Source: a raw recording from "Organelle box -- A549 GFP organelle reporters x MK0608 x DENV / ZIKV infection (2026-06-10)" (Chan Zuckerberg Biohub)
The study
Live A549 human lung adenocarcinoma cells carry one GFP organelle marker and one mCherry virus reporter. Wells are uninfected or infected with dengue or Zika virus, with MK0608 (an inhibitor of viral genome replication) or DMSO, its solvent.

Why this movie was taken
It is one of 9 fields of uninfected, DMSO-treated cells (well 012), the control for the Zika and drug wells with this marker. Top left: GFP-SEC61B (endoplasmic reticulum), maximum projection that may not span the whole cell depth. Top right: label-free phase, one plane, reconstructed from brightfield. Bottom left: mCherry pAL17, a ZIKV translocation sensor; from general knowledge, not the record, such sensors are anchored in the endoplasmic reticulum and enter the nucleus once cut by viral protease. Bottom right: merge, GFP green, mCherry magenta. Spinning-disk confocal, 0.352 µm per pixel; 4 frames at 0, 6, 12 and 18 h after the first. Contrast is fixed, gamma 0.7; bright parts can saturate. Bleaching, drift and focus are uncorrected. Cells can move, divide or detach unseen between frames; fields of one well may overlap.

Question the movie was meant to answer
Without virus or drug, how do the endoplasmic reticulum marker, the sensor's distribution and the cells look over 18 h, and does anything change?

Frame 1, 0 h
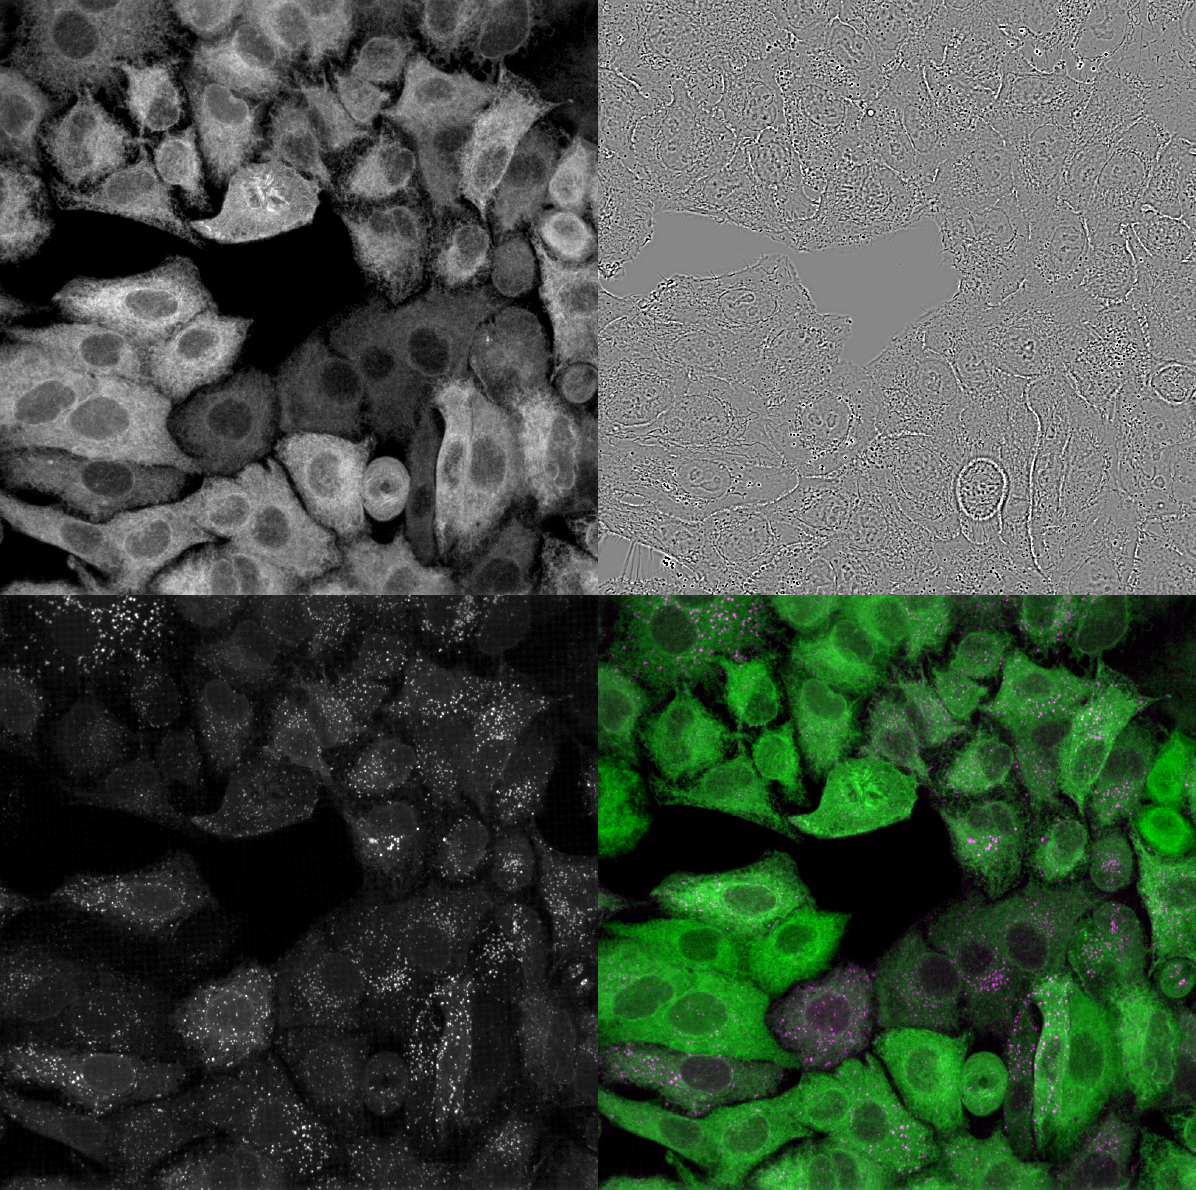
These A549 cells form an epithelial sheet of lung tumour origin. SEC61B belongs to the channel that passes new proteins into the endoplasmic reticulum (ER), so its GFP tag outlines that membrane network, which is continuous with the nuclear envelope. Dengue and Zika viruses are known to remodel the ER into replication sites, and their protease would cut the sensor, releasing mCherry to the nucleus, as in a similar ER-anchored reporter [PMC9640912]. Without virus or drug, this well tests how much ER, sensor and cell shape vary on their own.

At the start the sheet is nearly confluent, with flat, spread cells around an open gap of about 3,400 µm² and a smaller one at the field edge. The ER fills the cytoplasm, loosens into a mesh at thin cell margins and rims darker nuclei. SEC61B level differs widely between neighbours, probably because expression is uneven. One cell beside the gap has bright ER streaks where a nucleus would be expected, perhaps stacked membrane or ER reorganised in early mitosis. A rounded cell with ER wrapped around a small centre dark in both markers may be in mitosis, though it could be loosely attached or dying. A second, smaller rounded cell lies at the field edge.

The sensor is brightest in cytoplasmic puncta, perhaps lysosomes holding degradation-resistant mCherry, or aggregates. A weaker diffuse signal also covers the nuclei of most sensor-positive cells, at about the cytoplasmic level, and rims some of them, as ER anchoring would predict. One weakly SEC61B-positive cell is rich in diffuse sensor, nucleus included, while a narrow cell is strong in both markers, so the two vary independently.

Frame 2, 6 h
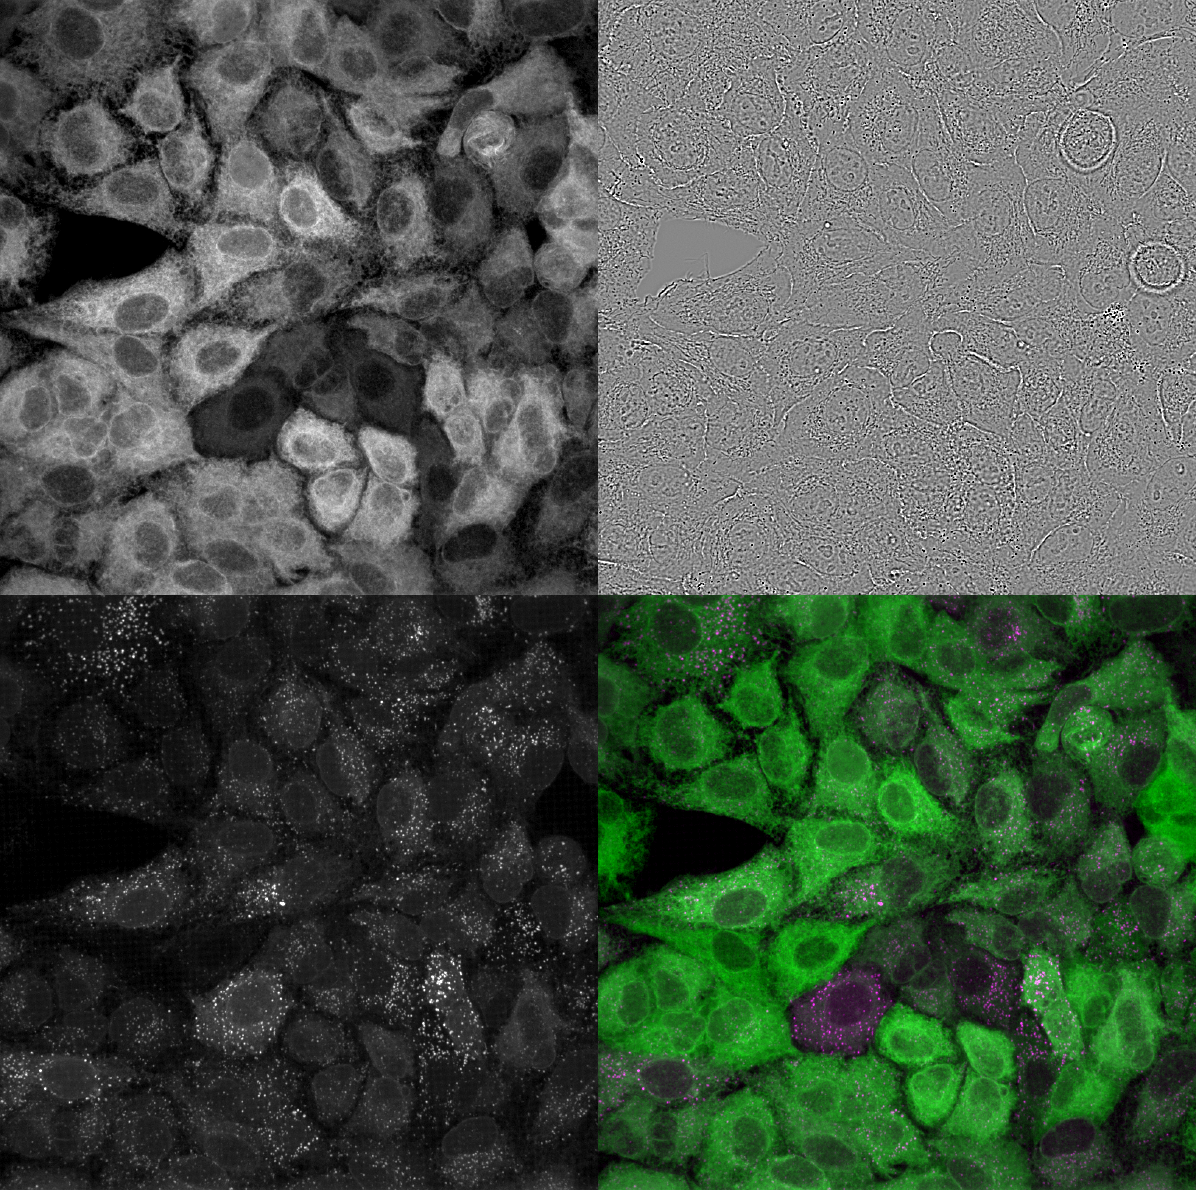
The sheet is closing its gap, probably through both migration and proliferation. Cells from both sides now meet across most of the space, leaving a pocket of about 900 µm², and ER fills the newly occupied area. Where one flat cell and the rounded cell lay at 0 h, four small, strongly SEC61B-positive cells now cluster. This supports the mitosis reading, with both cells probably having divided, although no division was seen. The narrow cell strong in both markers has likewise given way to two small cells with dense sensor puncta, probably its daughters. Nearby groups also hold more, smaller nuclei, and two newly rounded cells, one with whorled ER, may be dividing next.

The streaked cell is no longer recognisable; two bright cells with ordinary oval nuclei and no streaks occupy that area. If they are its daughters, the streaks may have been ER reorganised in mitosis; either way, such patterns need not last or signal infection. The sensor-rich cell persists with about a third less cytoplasmic SEC61B, while its weakly labelled neighbours hardly change, so uniform bleaching alone is an unlikely cause.

The sensor remains punctate, with weaker diffuse signal over the nuclei of sensor-positive cells at about the cytoplasmic level, as at 0 h. No nucleus fills with sensor while its cytoplasm empties, as expected without viral protease.

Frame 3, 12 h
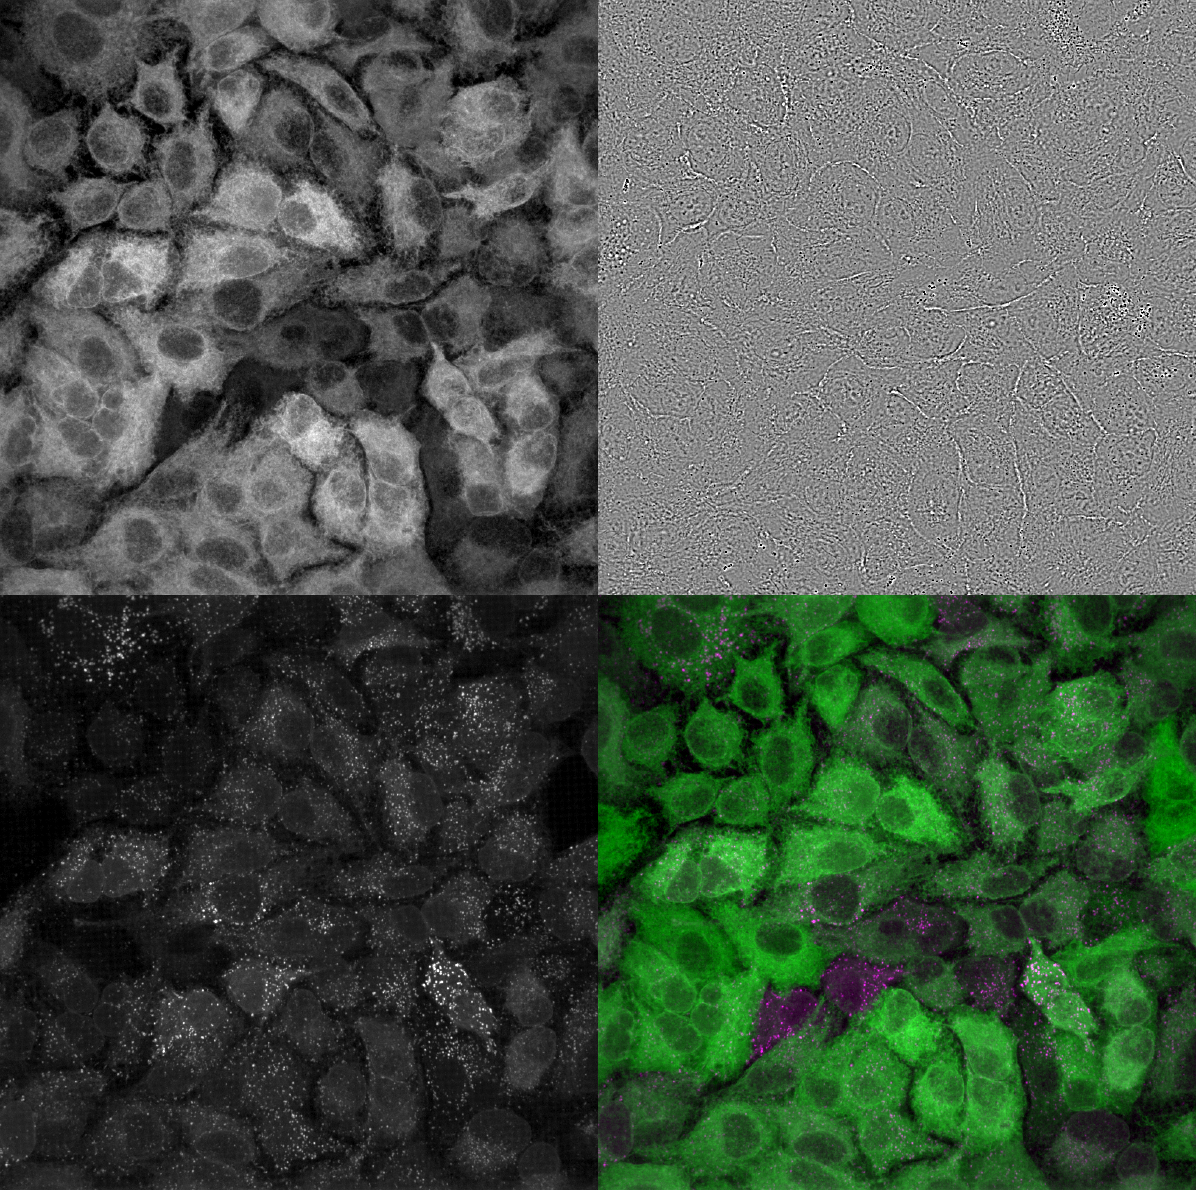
The sheet has closed its last gap and is now packing more cells into the same area. Cells have spread into the former pocket, where a strongly SEC61B-positive cell holds two adjoining nuclei. The sensor-dotted cell that edged the gap probably divided to produce them; other small nuclear pairs suggest more divisions nearby. Both rounded cells have gone from the phase view, so they probably divided or respread, though their daughters cannot be traced. A flat cell with a coarse ER mesh now lies where the whorled one was. The four-cell cluster has flattened, with ER spreading around its nuclei.

Two sensor-rich, weakly SEC61B-positive cells now occupy the place of the single one, with an ER-filled protrusion of a neighbour between them. Each has its own nucleus-sized oval of diffuse sensor, about 24 µm apart, so they are probably daughters. Their SEC61B is weaker again, while their diffuse sensor matches the earlier cell, as if SEC61B synthesis had fallen and growth and division were diluting what remains. One group shows unequal, crowded nuclei, possibly a multinucleate cell, as can occur in tumour lines.

Sensor remains punctate, with diffuse nuclear signal no stronger than cytoplasmic signal within the two sensor-rich cells, so growth and crowding alone do not mimic cleavage.

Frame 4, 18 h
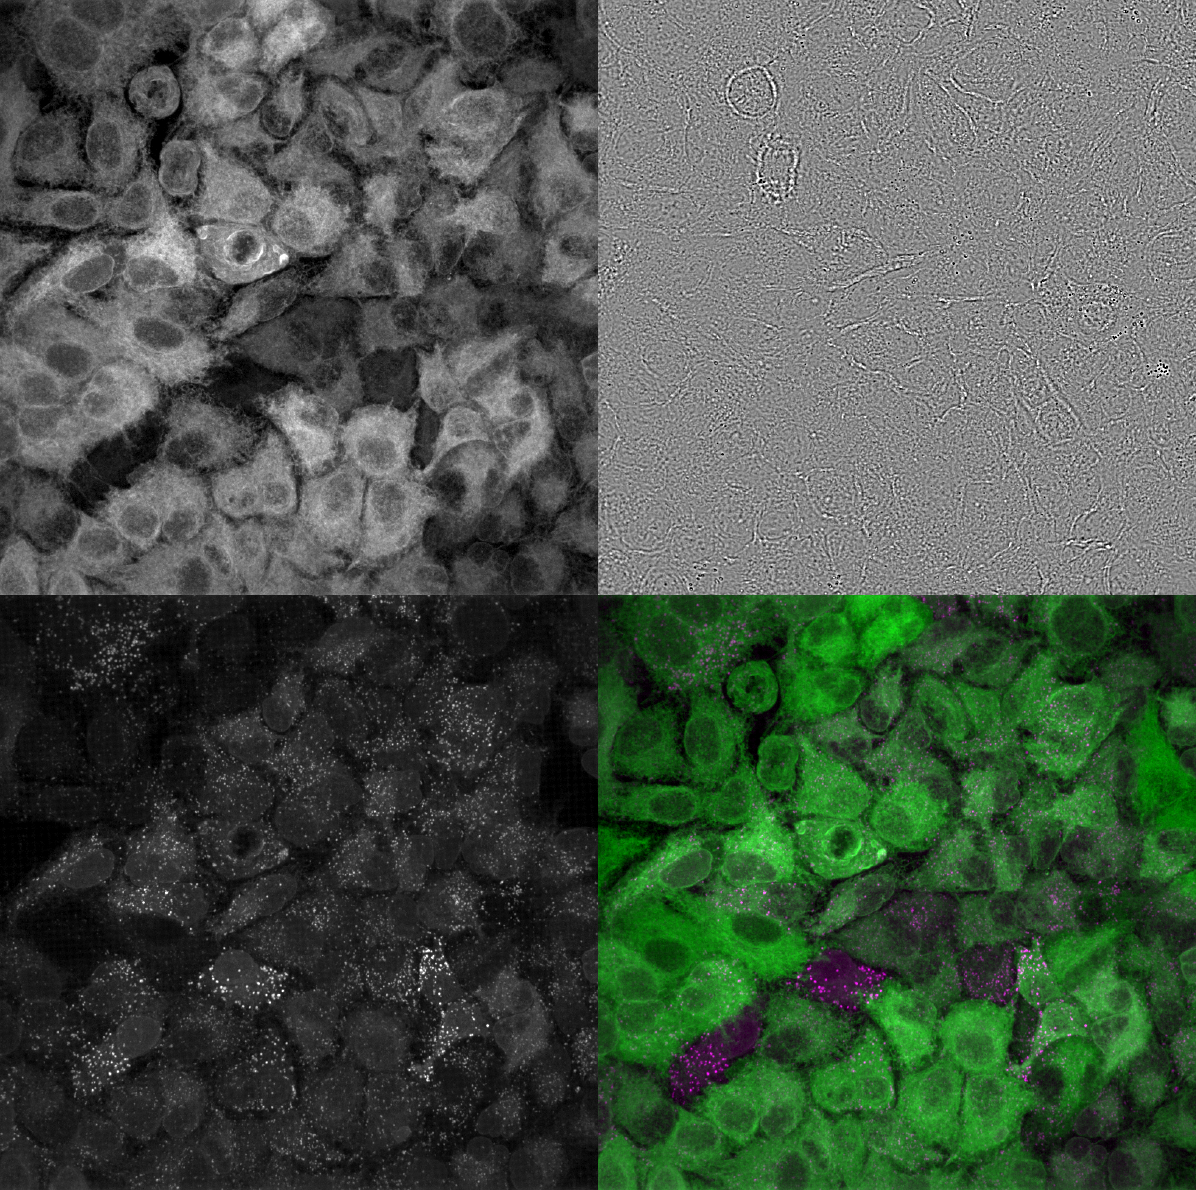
The sheet stays closed, but its cells keep rearranging and probably dividing. The two adjoining nuclei in the former pocket now lie about 21 µm apart, as expected of daughters that have spread. Two neighbouring cells have newly rounded up, and in one the ER surrounds a curved dark zone, probably where chromosomes and spindle exclude it in mitosis, as reported in dividing human cells [PMC9066052]. The other has an irregular outline, so detachment or death remains possible. Nearby, a cell that has not clearly rounded in phase shows bright ER layers around a centre dark in both markers and dense ER at both tips. Its diffuse sensor is excluded there, unlike in ordinary nuclei, so mitosis or early death are as plausible as high SEC61B expression or stress. Without virus, such ER patterns cannot by themselves indicate infection.

The two sensor-rich, weakly SEC61B-positive cells have moved to about 42 µm apart, with an ER-filled cell between them; they are possibly sisters. Each still has diffuse sensor over a smooth, nucleus-sized oval beside its puncta, at the same level as in the single cell at 0 h and close to the surrounding cytoplasm. This may be free mCherry released by ordinary breakdown, or signal from overlying cytoplasm; it is a steady baseline, not a new accumulation. Elsewhere the sensor is brightest in puncta, again with diffuse signal over many nuclei. The baseline therefore holds, but strong expressers could be miscalled positive if nuclear brightness were judged without the cytoplasm.

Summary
A549 cells migrate, divide and pack into a continuous sheet while each maintains an ER network joined to its nuclear envelope, which SEC61B outlines. At 0 h the sheet surrounded an open gap of about 3,400 µm². By 6 h about 900 µm² remained, and by 12 h cells had filled it. A rough count by eye rises from about 55 nuclei at 0 h to about 80 at 18 h, and single cells give way to close pairs, so division probably contributed along with spreading, though no division was caught. Rounded cells at 0, 6 and 18 h were probably mostly mitotic; the clearest ones at 0 and 6 h were no longer round in the next frame, and death or detachment cannot be excluded for all. The ER kept filling the cytoplasm and rimming nuclei, while individual cells showed streaks (0 h), whorls (6 h), coarse mesh (12 h) or layers (18 h). The sensor stayed brightest in cytoplasmic puncta, probably lysosomes or aggregates, with weaker diffuse signal over cytoplasm and many nuclei throughout. One sensor-rich cell at 0 and 6 h apparently gave two by 12 h, and these had moved further apart by 18 h.

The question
The movie answers partly. Without virus or drug, most cells keep a perinuclear and reticular ER and a punctate sensor in all four frames. What changes is the sheet: its gap closes (0 to 12 h), cells crowd, and some round up. SEC61B varies widely between cells; its mean over cell-covered area falls only about 4% and its brightest tenth about 10% over 18 h, which focus, bleaching or cell thickness could explain. Diffuse nuclear sensor is present from the start, usually near the cytoplasmic level, and does not build up in the traced sensor-rich cells. A Zika-infected field without drug looks different by 18 h: many nuclei carry at least five times the sensor of the surrounding cytoplasm, and many cells hold compact bright ER masses not seen here. Low nuclear signal is therefore not the baseline; a nucleus-to-cytoplasm ratio near one is. Six-hour gaps hide divisions and cell identities, and one field cannot give the rate of unusual ER patterns or false positives; the other eight fields could.

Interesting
1. Diffuse sensor covers many nuclei in uninfected cells at every time, most visibly in the sensor-rich cell and its probable daughters, where it stays steady for 18 h. Free mCherry may be released without viral protease and enter the nucleus, as plain mCherry does in HeLa cells [PMC13399571], or overlying cytoplasm may contribute. Confidence is high for the signal, low for its cause. Confocal stacks with a nuclear dye, mCherry immunoblots and a cleavage-site mutant would test this.

2. Some uninfected cells form ER streaks, whorls or layers, and another uninfected field of this well shows layered cells too. Certain overexpressed proteins are known to stack ER [PMC8430881]; mitosis, stress or early death are alternatives. Mitosis gains some support because the streaked cell lacked an ordinary nucleus at 0 h and two cells lay there at 6 h. Confidence is moderate that these patterns are real, low for the mechanism. Electron microscopy, a DNA dye, untagged cells, stress markers and comparison with SEC61B level would help.

3. The sensor-rich cell lost about a third of its already weak SEC61B between 0 and 6 h, and the decline continued in its probable daughters, to roughly a third of the starting level by 18 h, while diffuse sensor over their nuclei barely changed. The marker may be silenced and then diluted by growth and division, or turned over faster; cell thickness alone would be expected to change both signals. Confidence is high for the decline, low for its cause. Frequent imaging with lineage tracking, plus SEC61B transcript and protein measurements, would distinguish these.

